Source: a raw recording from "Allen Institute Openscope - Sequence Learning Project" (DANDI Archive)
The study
Head-fixed mice on a running wheel passively watch three 2 s natural movie clips (A, B, C) while two-photon microscopy images four visual cortical areas at two depths each. Random-order sessions come before and after training on a fixed A-B-C sequence. The study asks whether cortical neurons come to predict a learned sequence, and whether this is common to several areas.

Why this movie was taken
It is one excerpt of many, not chosen for what it shows. Clips and grey screen come in random order, with no earlier training on record, 1 min into the session. The mouse (680787, male, 96 days, Cux2-CreERT2;Camk2a-tTA;Ai93) has GCaMP6f in upper-layer excitatory neurons, brighter when a cell fires. Posteromedial visual cortex (PM), 269 µm deep. Left: fluorescence. Right: dF/F over each pixel's clip median, 0 to +62%; flickering speckle is noise. 142 frames, about 0.42 s apart, 0 to 59.25 s; 1.16 µm per pixel. Four raw frames are averaged and smoothed, so single spikes are not resolved; motion-corrected by the authors. Grey starts at 0.8, 4.8, 18.8, 32.8, 44.8, 56.8 and 58.8 s; clips fill the other times. Running is recorded at 0-3, about 27-42 and after 54 s, otherwise about 0 cm/s.

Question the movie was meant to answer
Which cells in PM change brightness, when, and does this relate to the clips, grey screen or running?

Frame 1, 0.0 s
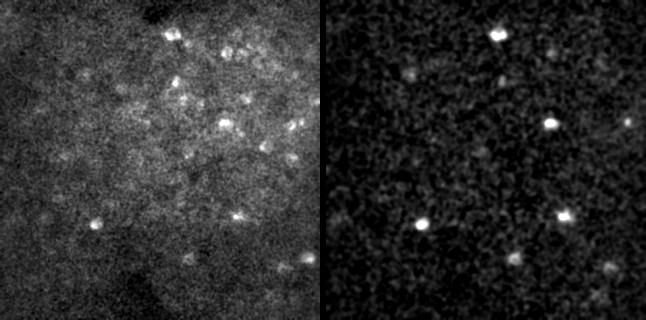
This is a sheet of excitatory neurons in PM, a higher visual area that receives input from V1 and thalamus, about 269 µm down, probably deep layer 2/3 near layer 4. When a neuron fires, calcium enters through voltage-gated channels and binds GCaMP6f, which brightens within tens to hundreds of milliseconds and fades over several hundred more, so each bright soma reports recent spiking, probably bursts. The haze between somata is mostly out-of-focus neuropil, and the dark gaps at two edges are probably blood vessels shading the tissue.

The experiment probes whether these cells follow clip content, the change to grey or the animal's running. With no earlier training on record, this excerpt serves as a baseline rather than a test of sequence prediction.

Right now a clip is playing and the mouse is running. Activity is sparse: about five somata stand strongly above their own medians, a few others weakly, and most of the field stays at the noise level. Several cells that are bright in raw fluorescence, including one near the lower right edge, barely register in dF/F, so their brightness is probably resting signal or indicator level. Because clip and running coincide, and firing may be spontaneous, one frame cannot assign a cause.

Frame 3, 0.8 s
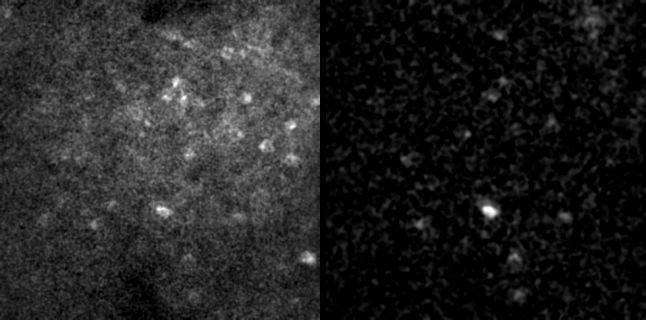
The set of active neurons turned over in under a second. The strongly active cells stopped firing, or nearly so, and faded as pumps and exchangers cleared their calcium. Their decline was staggered: the centre-right cell was already dimming at 0.4 s, while the top cell and the two lower flanking cells stayed bright until then and were near baseline by 0.8 s. A fade this fast fits GCaMP6f decay after brief bursts.

Meanwhile one quiet soma in the lower middle became the strongest signal in the field. Its faint rise at 0.4 s precedes the grey screen, so grey onset probably did not start it. Late clip content or spontaneous firing is likelier, though grey could have added to the peak.

Running continued throughout, so the fading cells were not simply tracking locomotion. Some were also falling before the clip ended, which hints at preference for particular moments, but one pass cannot show this. Running can also shift the focal plane slightly, which could exaggerate some changes.

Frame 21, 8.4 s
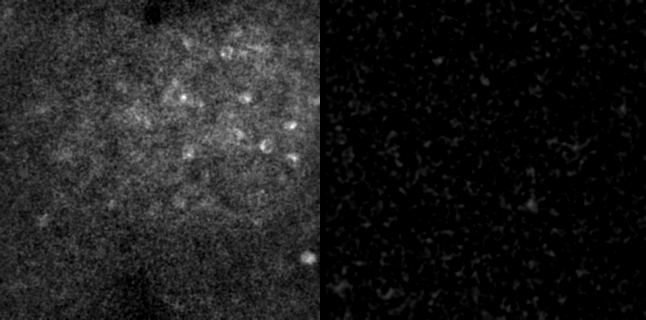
The neurons kept handing activity from one small group to another, then the sheet fell nearly silent. On grey, with the mouse still running, a lower-left neuron fired hardest at 1.3 to 1.7 s, with a fainter upper-left one. The lower-middle neuron dimmed from its 0.8 s peak and brightened again at 2.1 s, so it probably fired again on grey; this weakens clip content as its sole driver. By 3.4 s, after clip B began and running stopped, these had faded and one neuron in the upper-middle cluster fired strongly. At 4.6 s only a few central cells were modestly active.

From 5.0 s almost no soma stood out, and the quiet persisted at 7.1 and 8.4 s although clip B was playing again. The upper-middle neuron that fired about 0.6 s into the first B barely responded to this one, so a difference in clip cannot explain its silence. Lower arousal after running probably contributes, as known in V1, but chance or adaptation could also explain it. The background fell once grey began and was about 4% below its median at 5.9 s, perhaps from reduced neuropil activity, or a small focus shift.

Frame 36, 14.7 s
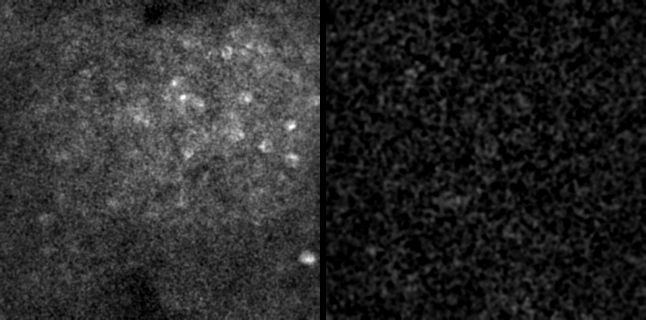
The sheet's quiet was broken by a short relay of bursts while the mouse stood still. A central neuron rose at 8.8 s, one in the upper-middle cluster peaked at 9.2 s and a third, left of centre, at 9.7 s, with a weaker signal at the right margin. By 10.5 s all had faded to baseline, so each fired only briefly. The upper-middle soma is the one that fired at 3.4 s.

Clip A began at 8.8 s, so this relay fits responses to early clip content, although the first rise is almost too early for that. The next three clips were all B and drew little: one weak soma in the lower centre at 11.8 s, another to its right at 12.6 s, and none by 13.4 s. Selectivity for A could explain the contrast, but the upper-middle neuron also fired early in B at 3.4 s, and firing may be spontaneous. The group that was bright late in clip A at 0.0 s, when the mouse ran, hardly responded to this A.

Stationary mice can thus still recruit some cells, which weakens low arousal as a full account of the earlier silence. At 14.7 s no soma stands out; the field-wide lift of about 5% could be neuropil activity or a small focus change.

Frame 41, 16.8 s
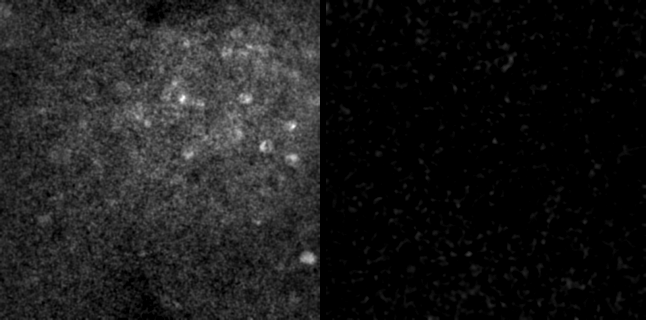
No neuron produced a clear burst during this interval. Instead, the shared background signal sank across the sheet: the faint lift persisted through 15.1 s, eased by 16.0 s, and by 16.8 s most pixels lay at or below their own medians, a fall of about 7% in all. A smooth fall over more than a second suits fading calcium in many axons and dendrites better than one cell stopping.

The mouse was standing still and clips were playing, so neither running nor grey onset caused this drop. The background can therefore fall without grey, though grey may still have added to the fall at 5.9 s. A slow change in cortical state, as known in quiet mice, could lower neuropil activity.

A small focus shift remains possible, but the right-hand somata keep their places and ringed outlines across the fall and mainly dim. The neighbour in the central cluster that fades is the soma that fired at 9.2 s, so falling calcium can explain it. Continued clips still recruit almost none of these cells.

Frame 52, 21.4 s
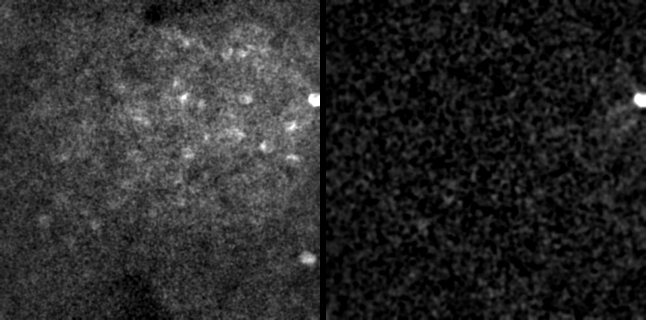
After several seconds of near silence, one neuron at the right margin fired hard. Its soma was at baseline at 20.6 s and exceeded the top of the dF/F scale by 21.4 s, so it probably fired a burst of many spikes. Other somata held their positions, so this is unlikely to be a bright cell sliding into view. The faint glow beside it could be its own dendrites, local neuropil or out-of-focus light.

The mouse was still, so running did not drive the burst. If grey lasted 2 s from 18.8 s, a clip had begun about 0.6 s earlier, which fits an early visual response; one event cannot exclude spontaneous firing. Grey itself recruited no clear soma.

The background also rose across the sheet by 21.4 s, consistent with clip-driven input activating neuropil. However, a ringed right-hand soma changed appearance too, so a small focus shift may contribute.

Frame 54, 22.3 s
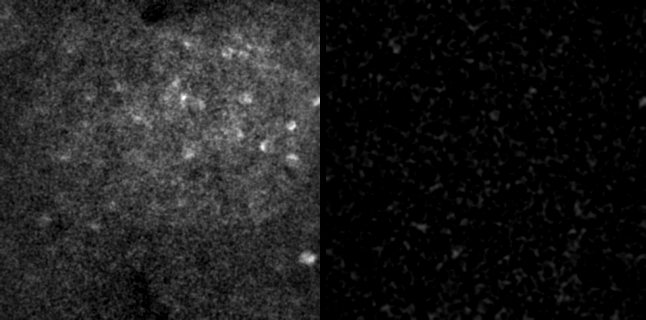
The right-margin neuron stopped firing, or nearly so, while its clip was probably still playing. Its soma went from above the top of the scale at 21.4 s, through a smaller, dimmer signal at 21.9 s, to a faint remnant at the edge by 22.3 s. A fall this fast fits a brief burst followed by calcium clearance rather than firing sustained through the clip. If the burst was visual, it probably marked clip onset or a short stretch of content. Because the cell sits at the field edge, a small shift could exaggerate its fade, although other somata largely held position.

No other soma took over. The background fell across the whole sheet, mostly after 21.9 s, so the rise seen at 21.4 s was not held by the clip. Waning neuropil activity could explain this, but so could a focus change, since a few right-hand somata altered their outlines. The mouse was still throughout, so running explains neither decline.

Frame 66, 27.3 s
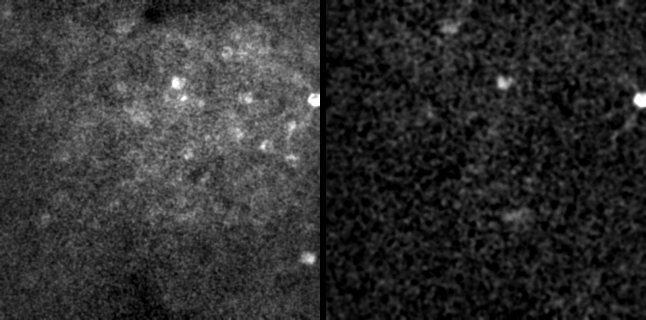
Several neurons and the surrounding neuropil became active together just as running began, after about five seconds in which the right-margin neuron gave the only clear signal. That neuron fired again at rest at 24.4 s, reaching over half the scale late in clip C, and was still fading at 24.8 s. By 27.3 s it again exceeded the top of the scale, an upper-middle neuron fired clearly, and two fainter, diffuse patches appeared, probably cells partly out of focus.

Thin processes now extend from the right-margin soma, supporting the earlier guess that its glow included dendrites. Calcium probably entered them as spikes travelled back from the soma.

Clip B began at 26.8 s, so this neuron's two strongest bursts were both seen about half a second after a clip onset, in A and then B. The 24.4 s burst breaks that pattern, so it is not simply an onset cell, and its firing at rest shows that running is not required. The upper-middle soma is the one active at 3.4 s, also about half a second into B, but it gave little or nothing in the four B clips between. Arousal may have amplified both cells, and a running-related focus shift may contribute to the background rise.

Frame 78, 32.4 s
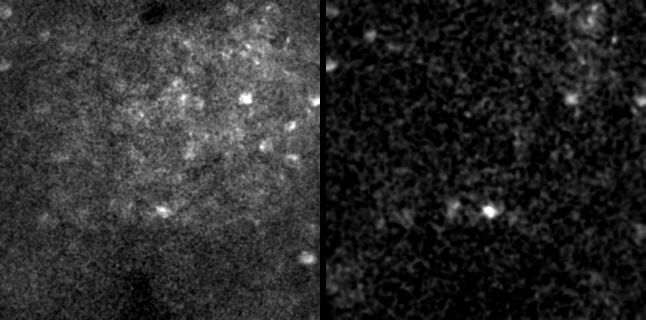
Running now coincides with a sustained rise in recruitment: different small groups of neurons fired in nearly every sampled moment, unlike the sparse bursts seen at rest. A top and an upper-left neuron peaked by 28.2 s and faded by 29.0 s, several others appeared briefly at 30.7 s, and a right-of-centre soma and others near the margins brightened by 32.4 s. Arousal probably raises these cells' responsiveness, as running does in V1. That is not a given here: in other work PM activity fell on average with running speed during visual stimulation, though individual cells varied (PMC8967903). Running-related focus shifts could create some of the weaker appearances.

The lower-middle neuron, the same soma as in the first run, rose by 29.0 s, peaked at 29.4 to 29.8 s, dipped at 30.7 s and was strong again from 31.1 to 32.4 s. This suggests repeated firing across clips C and B.

The right-margin neuron saturated again from 30.7 to 31.9 s, then dropped by 32.4 s. The frame in which it rose spans the change to clip B at 30.8 s, so it cannot show whether the burst came before or after. With its earlier burst late in C, either clip content or spontaneous bursting remains possible.

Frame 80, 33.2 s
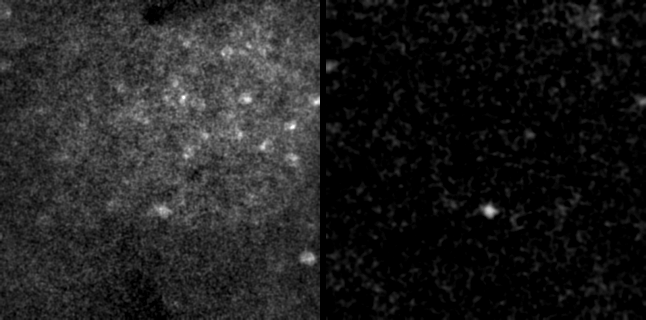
As clip B gives way to grey, the sheet loses much of its activity, but the mouse also slows at about this time, from a mean of 13 cm/s over 30 to 33 s to 3 cm/s over the next three seconds. Loss of visual input and falling arousal therefore cannot be separated here. The right-of-centre soma, still active at 32.8 s, drops to baseline by 33.2 s, and the background falls by about 4% across the field. Loss of clip-driven input would quiet both somata and neuropil, and a similar fall followed grey at 4.8 s, when the mouse was still; this makes grey a more plausible contributor to that earlier fall than I allowed. A focus shift could deepen the present drop.

One central neuron fires briefly: absent at 32.4 s, it is intense at 32.8 s and only a faint remnant at 33.2 s. That suits a short burst and rapid calcium clearance, but frame averaging cannot tell whether it fired to the clip's end or to grey.

The lower-middle neuron dims only modestly. It also stayed bright into grey during the first run, so running-related drive or continuing spontaneous firing may contribute, alongside lingering calcium.

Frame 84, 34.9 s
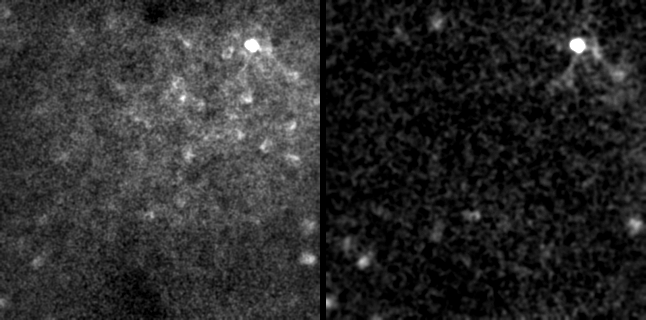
Around the end of grey, a neuron near the top right fired a strong burst. Its soma was at baseline at 34.5 s and above the top of the scale by 34.9 s, with two branching processes lit below it, probably dendrites. Clip C began at 34.8 s, but frame averaging cannot separate a rapid onset response from firing late in grey. Neighbouring somata held position, so a focus shift is an unlikely cause.

Grey itself did not silence the sheet. A lower-left neuron rose by 33.6 s and stayed active through 34.9 s. The neuron that was bright at lower left on grey during the first run is a different soma, about 50 µm away, but the present one was faintly lit then too, which weakly hints at running-related or grey-related drive. A diffuse upper-right patch came and weakened.

The lower-middle neuron faded almost to baseline by 34.5 s. Because the mouse had slowed to a mean of about 3 cm/s, this fade fits both waning running-related drive and calcium clearing after its last burst.

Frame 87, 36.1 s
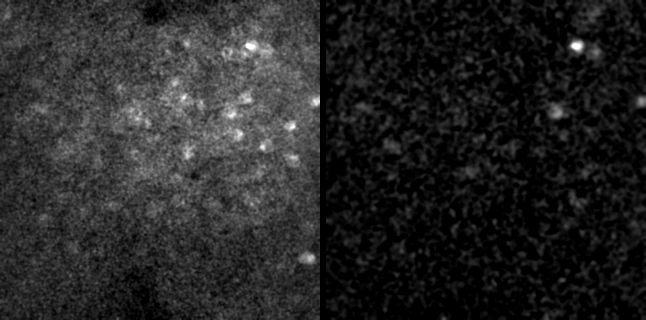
The neuron near the top right probably kept firing, or fired again, into clip C before winding down. Its soma stayed above the top of the scale through 35.7 s and shrank to a smaller signal by 36.1 s, while its processes had largely faded by 35.3 s. Thin dendrites clear calcium faster than a soma because they have more membrane per volume, though a slight focus change could also hide them.

With the clip on since 34.8 s, other neurons took brief turns. A soma beside the bursting cell and one below it were strong at 35.3 s, then a right-margin neuron and a central one at 35.7 s; all were weaker or gone by 36.1 s. This staggered order suits responses to different clip moments, but spontaneous firing remains possible.

The lower-left neuron faded by 35.7 s, nearly a second after grey ended. That allows a grey-related drive, but the mouse was running only slowly over these seconds, so a fall in running-related drive fits equally well.

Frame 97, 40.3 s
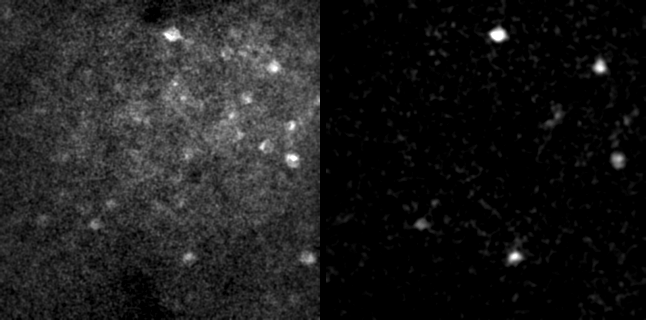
With the mouse running briskly again, the sheet handed activity between small groups faster than it did at rest, and not simply at clip onsets. A left neuron and a lower-right one were already firing hard at 36.6 s, as clip C ended, and stayed bright at 37.0 s. They faded by 37.4 s as upper-left, upper-middle and near-top-right cells brightened about 0.6 s into B. The grey-active lower-left neuron also glowed at 37.8 s, so grey is not its only trigger.

A right-of-centre neuron, strong by 38.7 s, fired alone as clip A took over. By 39.5 s its immediate neighbour had fired, as had an upper-right cell with thin processes lit nearby, perhaps its dendrites; a right-hand cell followed at 39.9 s. By 40.3 s the pair was almost dark, and a top neuron and a lower neuron, below the lower-middle one, were strong.

Four of these cells match somata that were active late in clip A at 0.0 s: the neighbour, the top, the lower and a modest lower-left neuron. The neighbour again led and the lower one peaked last. This partial return of a group, in similar order, suits tuning to moments of clip A while the mouse runs, but two passes are few.

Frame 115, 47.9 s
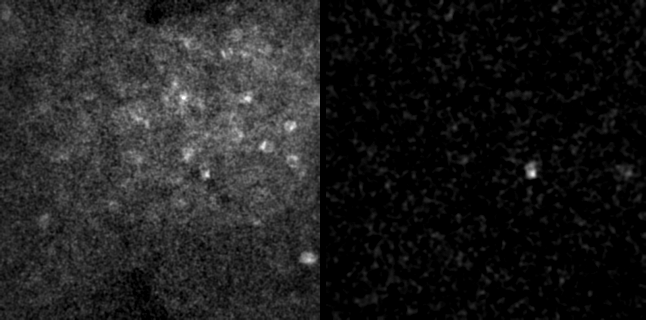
The sheet went from its broadest recruitment in this interval to near silence as running ended, while the same clip was repeated. At 41.6 s, in the second of three consecutive A clips, one upper-right neuron exceeded the top of the scale, a right-of-centre neuron fired strongly and several others, including the top and lower cells seen in the previous A, were active. The background was not raised; it was slightly below its median, with only a local glow near the active upper-right cells. By 42.9 s almost all had faded. The upper-right soma remained as a faint ring around its nucleus, so its calcium probably fell rather than the cell leaving focus.

The third A, from 42.8 s, found the mouse at rest and left these cells silent except the lower-left neuron, modestly active at 44.1 s. A change of clip cannot explain that contrast. Lost running-related arousal probably does, though adaptation to the repeat is possible. This lower-left soma is the one seen late in A at 0.0 and 40.3 s, not the one active on grey.

The background had dropped by 42.4 s, was lowest on grey at 45.4 s and partly recovered by 46.6 s, before clip C, so grey alone does not explain it. At 47.9 s one central neuron fired at rest, the same soma active at 4.6 s.

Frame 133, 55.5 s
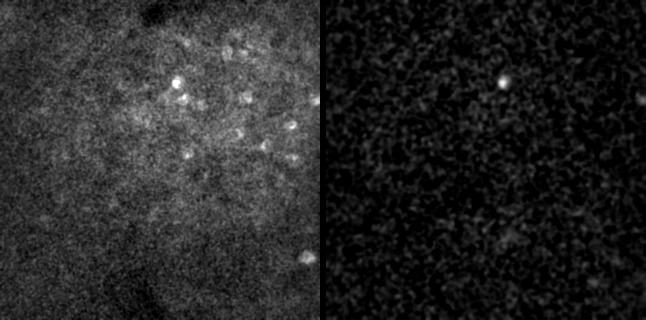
The sheet stayed sparse at rest, then its background rose once running had resumed. The central neuron was silent by 49.2 s. Late in clip A, the lower-left neuron brightened from 49.6 to 50.4 s, with a weak signal in the top neuron at 50.0 s and a burst left of the upper-middle cluster at 50.4 s; all were at baseline by 51.7 s. The lower-left and top somata were both active late in A at 0.0 and 40.3 s, so they probably prefer that part of the clip, and respond more weakly at rest.

The right-margin neuron held a moderate signal from 52.9 to 54.6 s through most of clip C, which began at 52.8 s. Its rise could be a clip response, but its earlier bursts came in other clips and at other moments. It also shows again that this cell does not need running.

At 55.5 s an upper-middle neuron fired strongly, 0.7 s into clip B. It is the same soma as at 3.4, 27.3 and 37.4 s, each 0.5 to 0.7 s into B, and it was weakly active at the same moment at 51.3 s. It probably prefers early B content, but it missed several B clips at rest and also fired in A at 9.2 and 41.2 s. The background rise suits arousal-driven neuropil activity, though focus may contribute.

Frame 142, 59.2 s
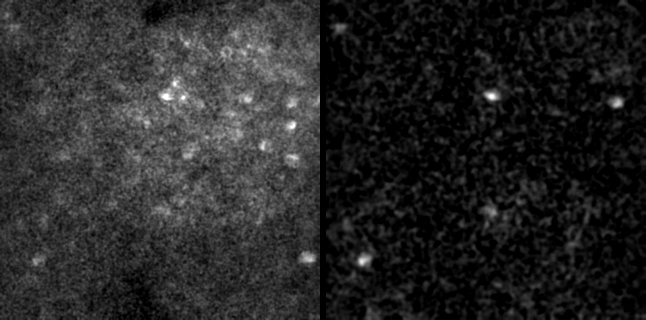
Running and grey now coincide, and the sheet stays active, so these neurons do not need an ongoing clip to fire. Late in clip B, by 56.7 s, a left neuron and a lower-right group fired strongly, the left soma with a thin process lit beside it, probably a dendrite. The left cell was dark by 57.1 s, just into grey, while the brightest lower-right soma faded only by 58.0 s.

The lower-middle neuron was already strong at 57.1 s and peaked at 57.6 s, about 0.8 s into grey. An upper-middle neuron burst by 58.0 s, over a second into grey and too late for lingering clip-evoked calcium. Grey was shown twice in a row, from 56.8 and 58.8 s. A lower-left neuron rose by 58.8 s, the same soma active on grey near 34 s, and a right-hand one strengthened by 59.2 s as the earlier pair dimmed.

This upper-middle burster is a neighbour of the 55.5 s cell, about 20 µm away, so it does not bear on that cell's early-B preference. The lower-middle neuron has fired strongly only during running, in grey and in all three clips. Grey at rest was near silent at 45.4 s, so running-related arousal probably contributes here, but spontaneous or grey-driven firing remains possible.

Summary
In this sheet of upper-layer excitatory neurons in PM, spikes admit calcium, GCaMP6f brightens, and clearance dims it within about a second. Few cells fired at once, and the active set turned over quickly. During the first run about five somata were active late in clip A (0.0 s), and a lower-middle neuron replaced them by 0.8 s, staying bright into grey. At rest the sheet was nearly silent (5.0 to 8.4 s, 16.8 s), broken by short bursts near the upper-middle cluster (8.8 to 9.7 s) and at the right margin (21.4, 24.4 s). From 27.3 s running accompanied frequent bursts in changing groups, with less activity as grey began and the mouse slowed (33.2 s). Much of the 0.0 s group fired again in clip A at 39.5 to 42.0 s. By 42.9 s, as running ended, most cells had faded although A was shown again. Bursts stayed sparse at rest until running resumed, when cells fired in the clip and then in grey (55.5 to 59.2 s).

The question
The movie answers partly. Running has the clearest relation: about 3.7 of the 50 most active sites were bright per frame during running and 0.5 at rest. The lower-middle neuron fired strongly only during running, in all three clips and in grey (0.8, 29.4, 31.9, 40.8, 57.6 s). Running is not necessary (right-margin neuron at 21.4 and 52.9 s). In other work PM activity fell on average with running speed during visual stimulation (PMC8967903), so one field should not be generalised.

Clip relations show once repeats are aligned to the recorded clip order. A lower-left neuron was active late in clip A, strongly in two of three running passes (0.0, 42.0 s) and weakly in most resting ones (44.1, 50.4 s), and little in other clips. A top, a lower and a right-of-centre neuron responded in A during running and hardly or not at all at rest. One upper-middle neuron fired 0.5 to 0.7 s into B at 3.4, 27.3, 37.4 and 55.5 s, but not in every B, and also in A. The right-margin neuron followed no single clip. Grey lowered the background slightly (mean about 2.5%) but did not stop firing during running. With few repeats, and cells picked after the fact, these preferences are likely rather than proven. Sequence prediction is not tested.

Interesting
1. Part of the 0.0 s group returned in clip A at 39.5 to 42.0 s, the right-of-centre cell leading and the lower one peaking late, but mostly failed in the third A from 42.8 s, at rest. Running may gate a clip response; adaptation is the rival. Confidence is moderate for the return, low for gating. Many A repeats in each state, with the first repeat compared with later ones, would test it.

2. The background fell after all six grey onsets, as it did after every change from clip to grey in V1 of the same mouse during steady running, but not consistently in PM at a later session, mostly at rest. It also fell without grey (16.8 s). Visual input and slow state probably both drive neuropil; focus could contribute. Pupil tracking with a calcium-insensitive marker would separate them.

3. Close neighbours fired apart: an upper-middle pair about 20 µm apart (55.5 and 58.0 s) and a right-of-centre pair about 13 µm apart, of which one fired in C at 35.3 s without the other and the other in A at 41.6 s alone. Confidence is high for separate firing, low to moderate for different tuning. Many aligned repeats with neuropil correction would test it.

4. The lower-right edge soma stayed bright in raw fluorescence but within 10% of its median, and looks filled where others show dark nuclei. It may have high resting calcium, steady firing or indicator in its nucleus. Targeted recording and histology would tell.

